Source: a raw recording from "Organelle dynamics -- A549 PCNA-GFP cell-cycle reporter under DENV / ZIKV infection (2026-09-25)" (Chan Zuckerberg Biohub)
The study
A549 human lung adenocarcinoma cells with endogenously tagged PCNA-GFP, a reporter of S-phase DNA replication foci, were filmed uninfected or with Dengue or Zika virus at MOI 5, on a microscope combining label-free and light-sheet imaging. Seeding was 70,000 cells per well.

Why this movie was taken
It is one of 33 fields of the uninfected control well (C2), for comparison with the Dengue (C3) and Zika (C4) wells. It was not chosen for what it shows and may be uneventful. Left panel: PCNA fluorescence in white. Right panel: label-free phase of the same field, one plane. There are 91 frames, 30 min apart, from 3 h to 48 h after the other wells were infected; no virus was added here. Scale 0.227 µm per pixel. Fluorescence is a projection that may not span the cells' whole depth, reduced in size and shown at gamma 0.55 with fixed contrast, so grey level is not proportional to intensity and the brightest parts can saturate. Bleaching, drift and focus are uncorrected. Virtual-stain channels are not shown. Fields of one well can overlap, so they are not independent replicates.

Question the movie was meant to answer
Without infection, how do the PCNA signal, cell cycle and appearance of these cells behave over about two days?

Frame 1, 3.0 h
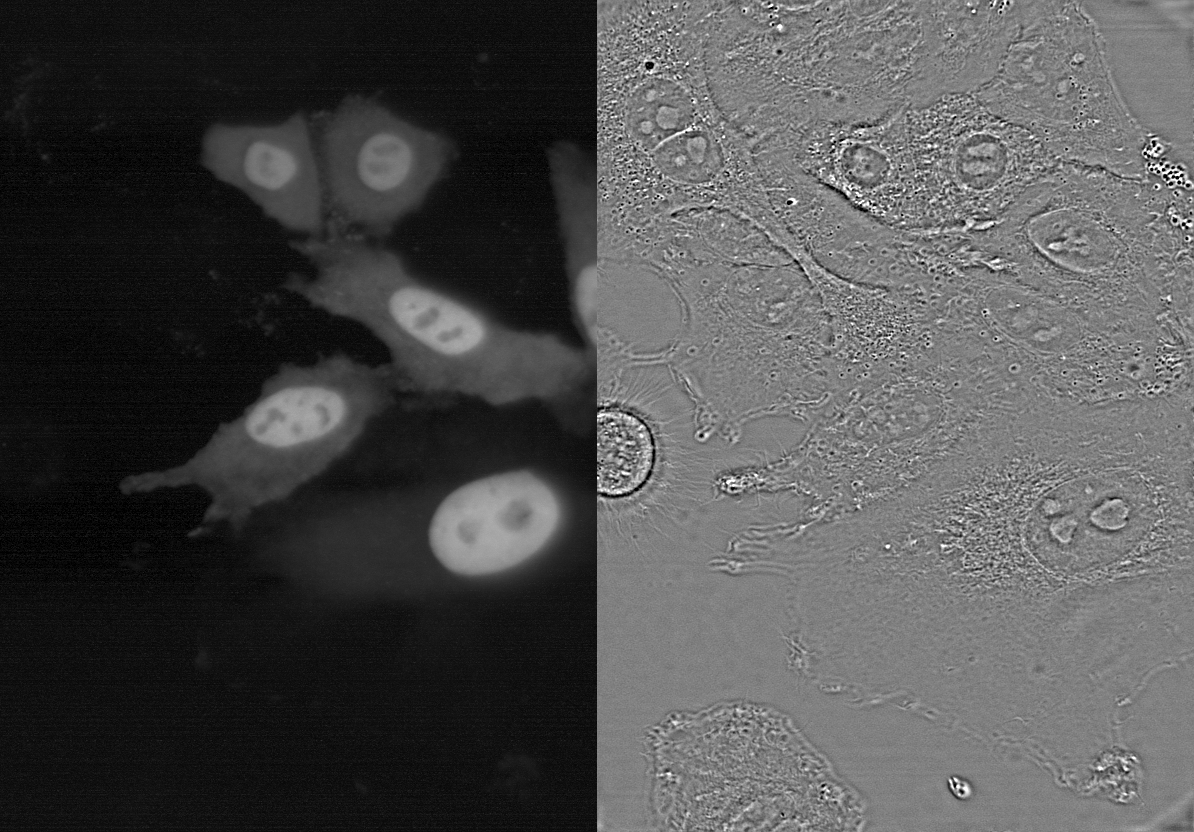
These are A549 lung adenocarcinoma cells, spread and motile on the substrate, carrying GFP on their own PCNA. PCNA is the ring-shaped clamp that holds DNA polymerases on the template. In cycling cells it is known to be diffuse in the nucleus in G1, gather into foci at replication sites through S phase, become diffuse again in G2, and spread through the cell when the nuclear envelope breaks down. This uninfected field will show how that cycle runs without Dengue or Zika.

No labelled nucleus shows clear replication foci now. PCNA fills each nucleoplasm fairly evenly and is excluded from nucleoli, which match the dense bodies in phase, so these cells are probably in G1 or G2, though fine early-S foci could escape this projection. The two neighbours with small, dimmer nuclei may be sisters early in G1; the very large, bright nucleus could be in G2 or polyploid, which one frame cannot settle. A fainter cytoplasmic pool outlines several cells, exaggerated by the display gamma.

Many cells in phase, including one with two closely apposed nuclei, show almost no PCNA signal, so the reporter follows only a subset. One unlabelled cell is rounded with radiating retraction fibres, consistent with mitosis, although detachment or death is possible.

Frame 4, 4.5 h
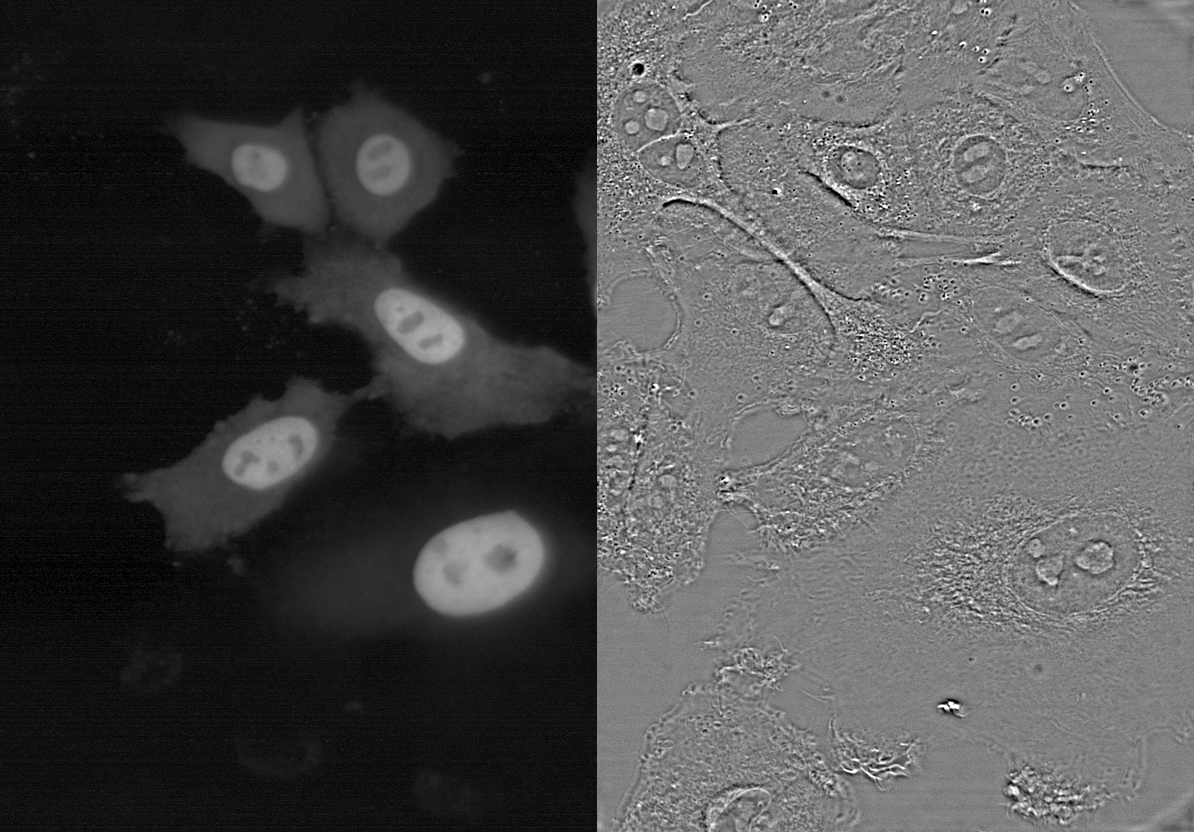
The cell that had rounded up with retraction fibres was most likely in mitosis, not detaching or dying. Within half an hour, two flattened cells separated by a sharp boundary occupy its place, and by 4.5 h they have spread further, with nuclei and nucleoli discernible. This fits late mitosis at 3 h followed by rapid cytokinesis and respreading. In other adherent cells, retraction fibres keep the mitotic cell anchored and guide the daughters' respreading. Both cells lack detectable PCNA-GFP, so the reporter cannot confirm this exit.

None of the labelled cells enters visible S phase: PCNA stays diffuse outside the nucleoli, without persistent foci. Ninety minutes is too short to tell G1 from G2.

Meanwhile, the cells remodel their edges, probably through actin turnover. The labelled cell beside the gap replaces finger-like projections with a broader front, the very large cell develops ruffles at its free margin, and the unlabelled cell below moves further into view.

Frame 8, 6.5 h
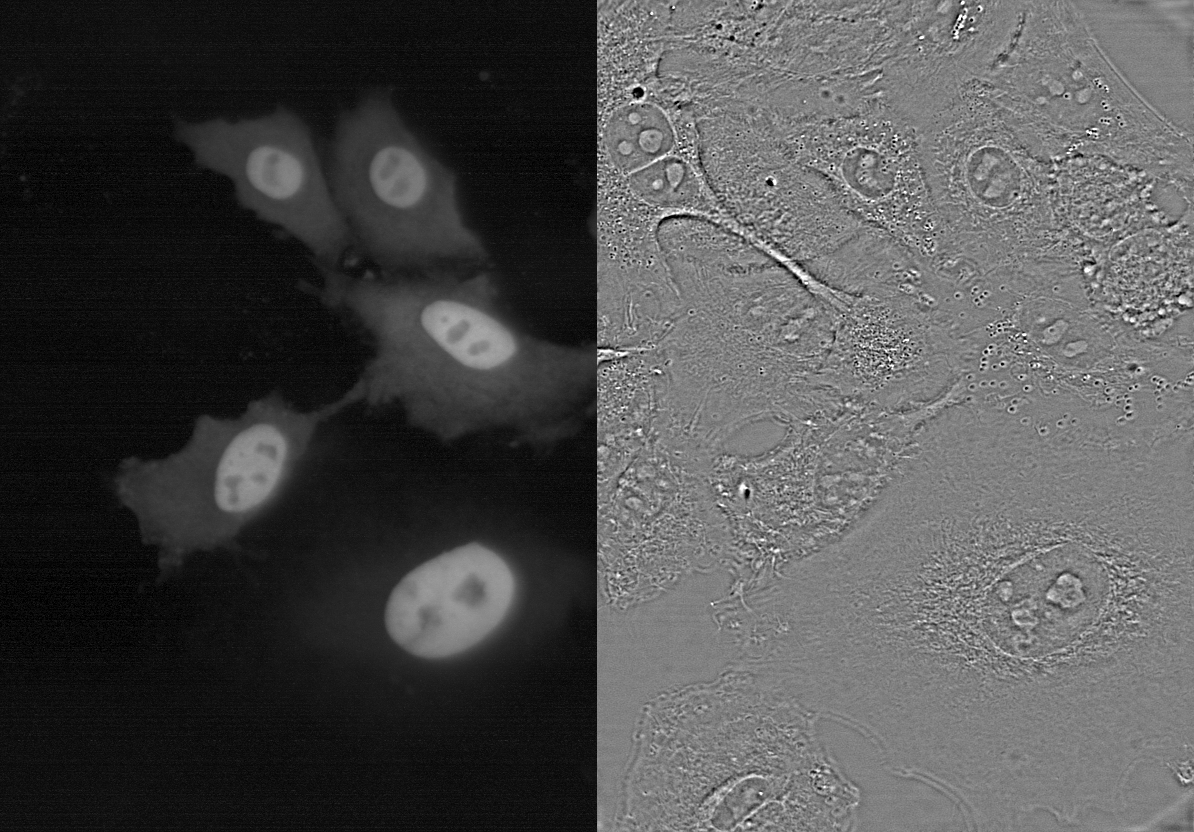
A second unlabelled cell, to the right of the two small-nucleus neighbours, passes through mitosis. At 5.0 h its nucleus and nucleoli are still distinct. By 5.5 h the nuclear outline has given way to a granular centre, consistent with envelope breakdown, and by 6.0 h two rounded, blebbing daughters sit side by side with retraction fibres. At 6.5 h they are flattening again. Nuclear disassembly to two daughters thus took about an hour. The blebs probably reflect high actomyosin pressure late in cytokinesis, and respreading argues against apoptosis. With no detectable PCNA-GFP, this division also escapes the reporter.

The labelled cells still show diffuse PCNA without clear foci, so none has visibly entered S phase. They remain motile: the central cell shifts away from its lower neighbour, drawing their contact into a thin strand, while that neighbour's nucleus rotates, probably under cytoskeletal forces. The very large cell's ruffles largely collapse, leaving a smooth, thin lamella.

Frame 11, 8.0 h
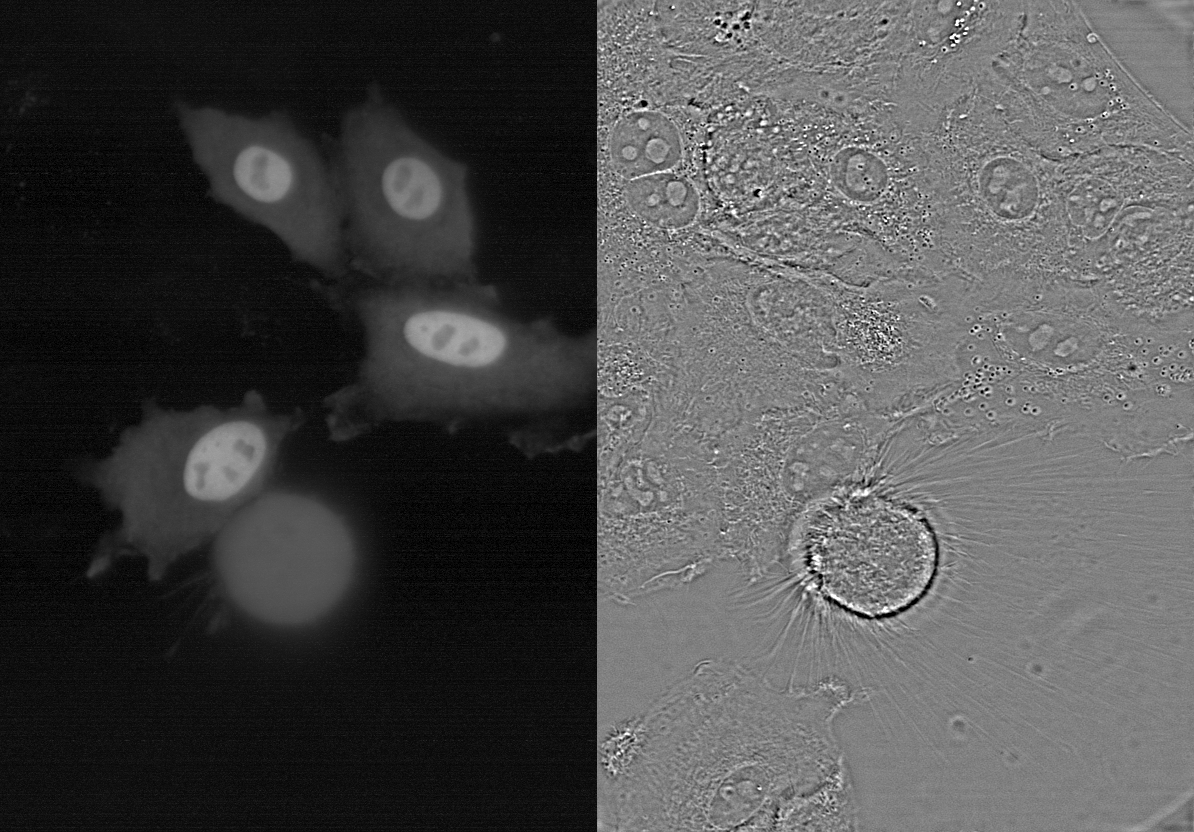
The very large labelled cell has entered mitosis, the first entry the reporter captures here. At 7.5 h it was still flat, with nucleoli and diffuse nuclear PCNA; by 8.0 h it is a sphere with PCNA throughout, showing that its nuclear envelope has opened. The signal dims mainly because the nuclear pool is diluted into the whole cell. Mitotic rounding, probably driven by cortical actomyosin tension and osmotic pressure, withdrew the broad lamella toward the lower-left neighbour, leaving retraction fibres across its former footprint. The chromosomes cannot be resolved, so its exact stage is uncertain. This supports the earlier G2 reading, with S phase probably finished before 3 h, but polyploidy remains possible.

Beside the unlabelled binucleate cell, a compact two-lobed body at 7.0 h spreads by 7.5 h, probably daughters respreading, though a settling cell is possible. The earlier daughters on the right flatten and regain visible nuclei. The thin contact strand between the labelled cells breaks; the remaining labelled nuclei stay free of foci.

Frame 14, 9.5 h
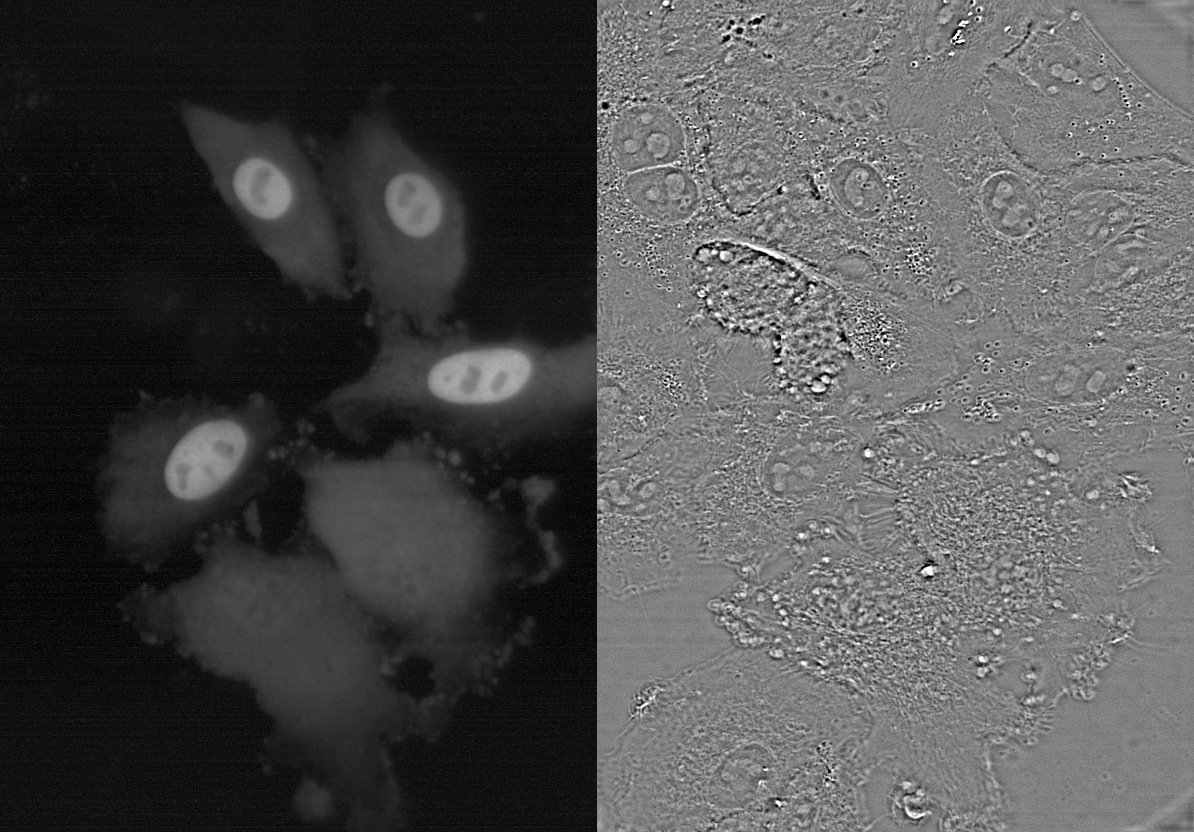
The very large labelled cell completes mitosis. It stays spherical at 8.5 h, and by 9.0 h two daughters with a cleft between them are already throwing out ruffled lamellae over the ground their mother had vacated. Flat mother to two daughters therefore took no more than about 90 minutes. By 9.5 h they are broad and flat, probably through renewed actin-driven protrusion and adhesion as cortical tension falls. PCNA still fills both bodies without a brighter nucleus, so it has not visibly reaccumulated in the nuclei even though the cells have respread. Nuclear import is probably lagging, and cell thickness may mask an early rise.

The unlabelled cell below the binucleate one rounds up between 8.5 and 9.0 h and is two blebbing lobes by 9.5 h, consistent with cytokinesis. Its sphere gives a very faint signal, perhaps trace PCNA-GFP or autofluorescence made visible by thickness, so "unlabelled" may mean very dim.

The other four labelled nuclei remain diffuse, with no replication foci resolved.

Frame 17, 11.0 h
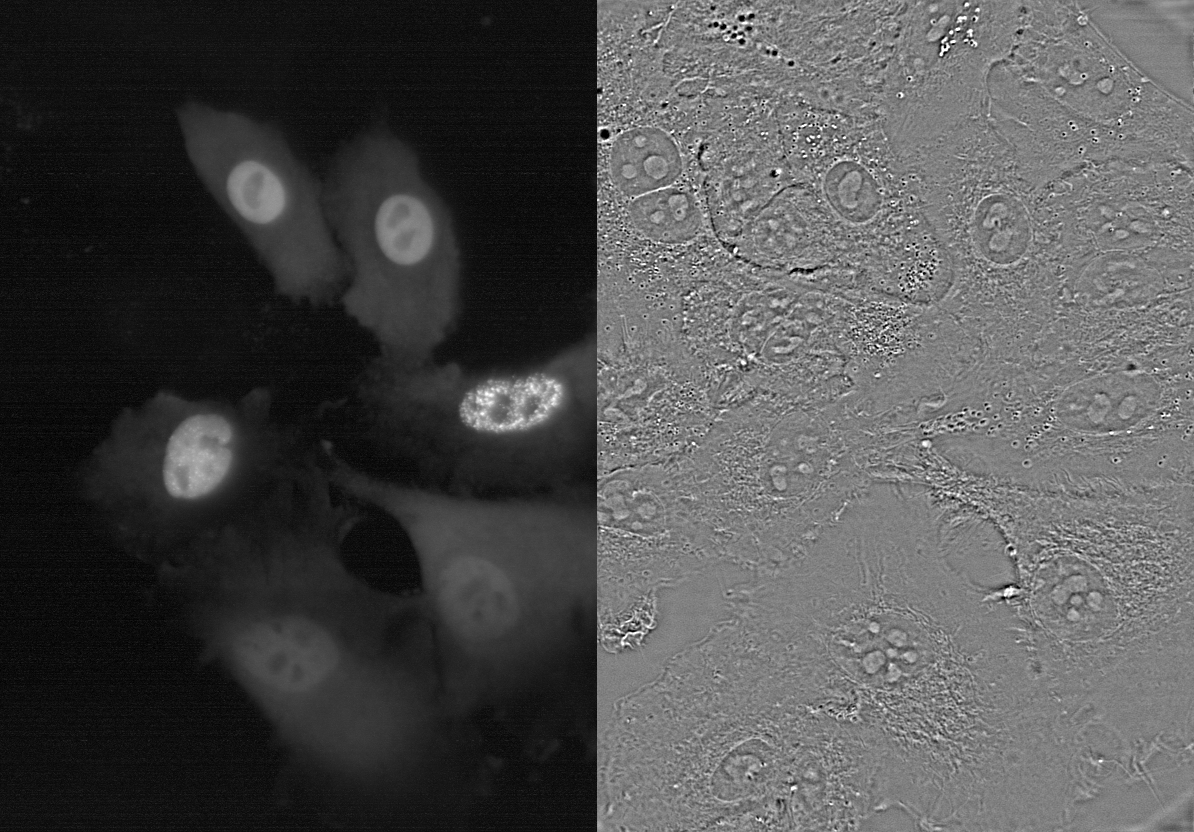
The central labelled cell crosses from G1 into S phase, the first replication onset the reporter catches. Its PCNA is diffuse at 9.5 h, shows a few faint specks at 10.0 h and fills the nucleoplasm with bright foci by 10.5 h, while the signal between foci falls. Soluble clamps are probably being loaded by RFC at newly fired origins. Many small foci across the nucleus fit early S better than local repair, and place this cell's earlier diffuse state in G1. Its lower-left neighbour turns finely mottled at 11.0 h, possibly the same step, but one frame is not enough. The two small nuclei remain diffuse.

The very large cell's daughters now re-import PCNA: faint nuclei emerge from 10.0 h and are clear in both by 10.5 h, with multiple nucleoli visible in phase. Nuclear recovery thus trails respreading, as suspected. The daughters pull apart, opening a gap between them, while the later unlabelled pair flattens and regains visible nuclei.

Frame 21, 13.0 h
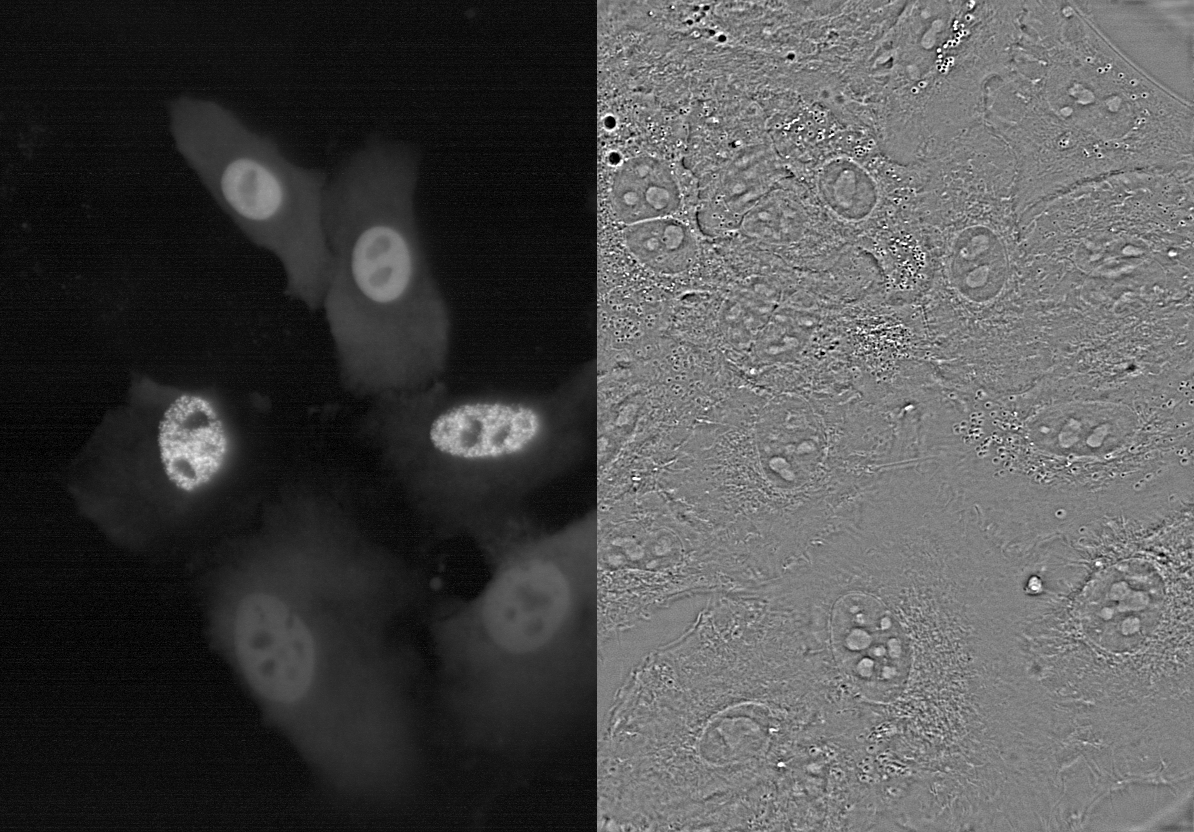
The lower-left neighbour of the central cell has also entered S phase: the mottling at 11.0 h was the start of it, because by 11.5 h its PCNA is concentrated into bright foci on a darkened nucleoplasm, and they persist. It follows the central cell by roughly an hour. In both nuclei the foci then become denser and less individually distinct, filling the nucleoplasm around the nucleoli by 13.0 h. Probably more origins are firing across euchromatin, though overlap in projection contributes. Neither nucleus shows the large, sparse foci known from late S.

The two small-nucleus cells still keep PCNA diffuse after ten hours, consistent with a long G1, but G2 is not excluded.

The very large cell's daughters gain nuclear contrast as import continues, without foci, as expected in early G1. The right daughter retracts its tapered process by 11.5 h, shedding fragments. A compact refractile body with faint PCNA signal remains between the daughters, possibly a midbody remnant or retraction debris.

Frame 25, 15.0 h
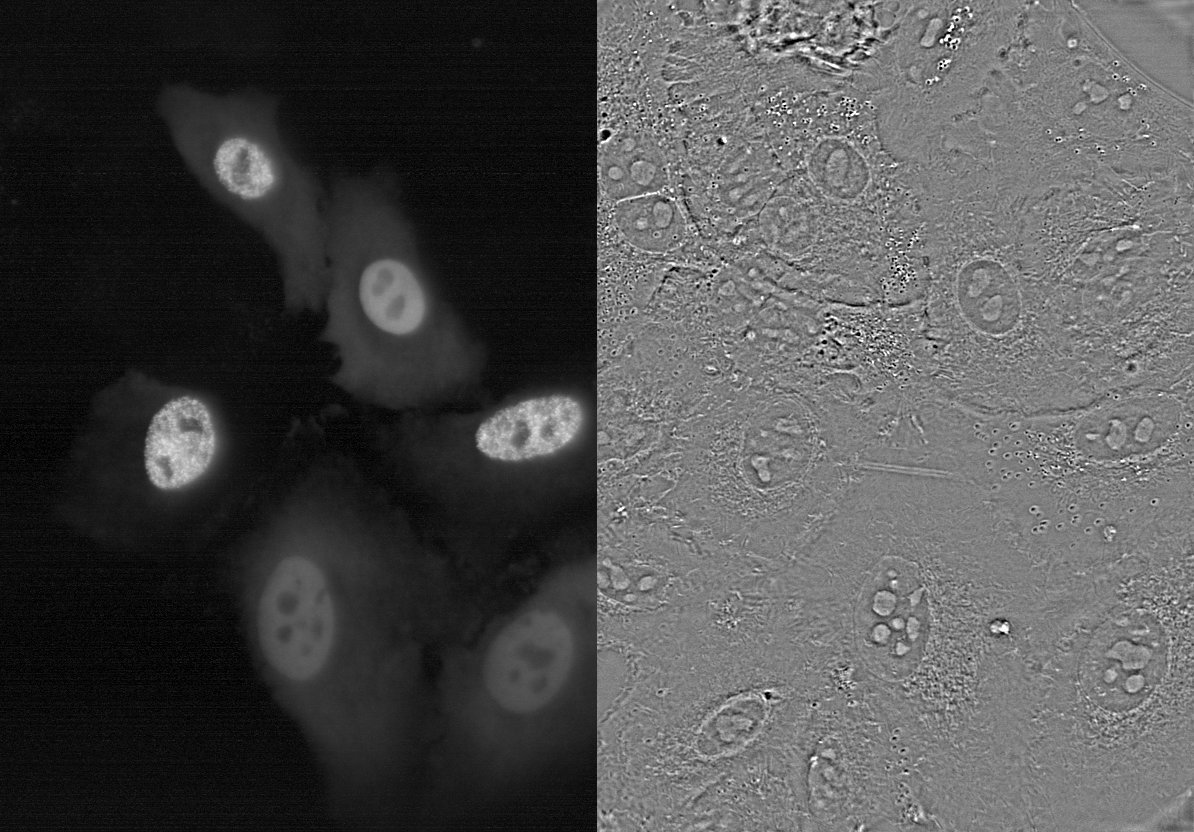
The upper-left of the two small-nucleus cells enters S phase: its PCNA is diffuse at 13.0 h, crowded into foci by 13.5 h and still focal at 15.0 h. That places its earlier diffuse state in G1, observed for at least ten hours. The other small nucleus stays diffuse; if the two are sisters, which remains unproven, their G1 lengths differ, as is known for sister cells elsewhere.

In the central cell and its lower-left neighbour, replication continues. Their foci merge into a finer, lower-contrast pattern, most clearly in the neighbour, probably because many forks are active in overlapping domains. Neither shows late-S clusters, four hours or more after onset.

The very large cell's daughters remain in apparent G1 six hours after division, and their spreading edges largely close the gap between them.

At the upper border, a cell without detectable PCNA-GFP is round with retraction fibres at 14.5 h and broad and irregular by 15.0 h, probably dividing, though daughters are not yet resolved.

